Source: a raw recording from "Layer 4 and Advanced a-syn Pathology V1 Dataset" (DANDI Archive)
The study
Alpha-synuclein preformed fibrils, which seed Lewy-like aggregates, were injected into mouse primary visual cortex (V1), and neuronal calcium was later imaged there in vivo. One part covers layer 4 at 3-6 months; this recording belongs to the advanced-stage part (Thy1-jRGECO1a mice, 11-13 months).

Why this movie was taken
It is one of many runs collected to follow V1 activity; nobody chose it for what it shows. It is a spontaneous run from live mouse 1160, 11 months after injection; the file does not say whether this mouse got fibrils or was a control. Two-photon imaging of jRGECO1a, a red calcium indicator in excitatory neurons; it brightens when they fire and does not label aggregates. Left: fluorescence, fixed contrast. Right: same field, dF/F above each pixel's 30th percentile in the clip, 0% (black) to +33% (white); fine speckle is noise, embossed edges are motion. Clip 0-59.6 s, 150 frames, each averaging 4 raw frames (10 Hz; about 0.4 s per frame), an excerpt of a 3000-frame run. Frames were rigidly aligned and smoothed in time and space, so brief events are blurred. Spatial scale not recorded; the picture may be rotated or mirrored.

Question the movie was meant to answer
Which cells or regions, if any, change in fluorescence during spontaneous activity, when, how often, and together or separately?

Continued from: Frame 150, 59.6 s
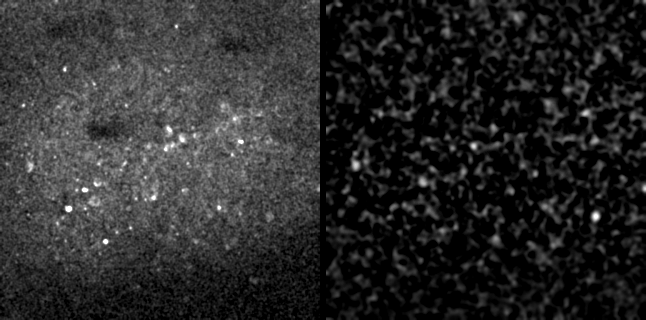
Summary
Excitatory neurons in V1 fire through recurrent, thalamic and arousal-related inputs. Spikes admit calcium, jRGECO1a brightens, and pumps and buffers then restore baseline. In this movie a sparse, changing set of neurons fires in bursts, typically three to five sources at once, and most episodes last no more than about two seconds. Three neurons recur most. One ring-shaped central-cluster neuron fires at 0.0, 8.8, 15.2, 18–23, 28–34, 42.4, 44.8, 54.0 and 56.4 s; in its longest period, 28.4–33.6 s, it peaks near +70% and falls to near baseline by 34.4 s, so continued firing probably sustained it. A lower-cluster neuron fires at 0.0, 16.0, 18–21, 29.6, 54–56 and 58.8 s, often starting with the central one. The edge neuron has eight strong episodes, at 2–3.6, 12.4, 14–16, 25, 31–32, 36, 48 and 57–58 s. Brief shared events, in which neuropil rises alongside scattered cells, peak at 2.8, 8.8, 19.2, 24.8, 30.4, 36.0, 46.0, 48.8 and 50.8 s, with a weaker one at 58.0 s. The largest, at 50.8 s, lifts neuropil about 7% and recruits roughly fifteen sources. Shared input or arousal would explain them. The largest vessel gap barely brightens at 2.8 or 50.8 s, so those are not refocusing; at 46.0 and 48.8 s vessel gaps brighten too, so focus may inflate the diffuse part.

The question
The movie answers it. Scattered somata and compact sources clearly change, mostly in separate bursts; many fire once in the minute, while the most active fire about six to ten times. Groups also act together in about nine brief neuropil events a minute, each lasting about one to three seconds; three of the four strongest fall between 45.6 and 51.2 s. Another run from this mouse and one from a different mouse show similar rates, about nine to ten a minute. Exact spike numbers and onset order within a shared event remain unresolved because of smoothing, noise and small focus changes. The mouse's treatment is unknown, so none of this shows an effect of alpha-synuclein, although cortical fibril pathology in another area raised spontaneous activity and synchrony [PMC8643497].

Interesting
Two neurons in different clusters, one central and one lower, start together at 15.2, 18, 22.4, 28.8 and 53.6 s and are both raised at 0.0 s. Their signals correlate (r about 0.45), more than any time-shifted comparison, yet neither follows the neuropil. They may share a specific input or belong to one small ensemble. Confidence is moderate, because the pair was noticed first and tested afterwards, and the link is weaker late in the clip. Test it over all 3000 frames and in other runs of the same field.

The edge neuron does follow the neuropil (r about 0.35, beyond about 99% of time-shifted comparisons), but it also fires alone at 14.8 s, misses the 46.0 s event and is weak near 50.4 s. It may be coupled to population state or arousal. Neuropil in V1 is spatially coherent and varies with brain state in other work [PMC5519560]. Confidence is moderate; record pupil and running.

Many responders are nearly invisible at rest, whereas the brightest puncta show no sustained transients. Puncta fit non-responsive jRGECO1a in lysosomes, which raises resting brightness and lowers responses [PMC4846379], or lipofuscin; dim cells may have low resting calcium or lie partly out of plane. Confidence is high for the contrast and moderate for its cause. Spectral imaging and LAMP1 staining would separate them.

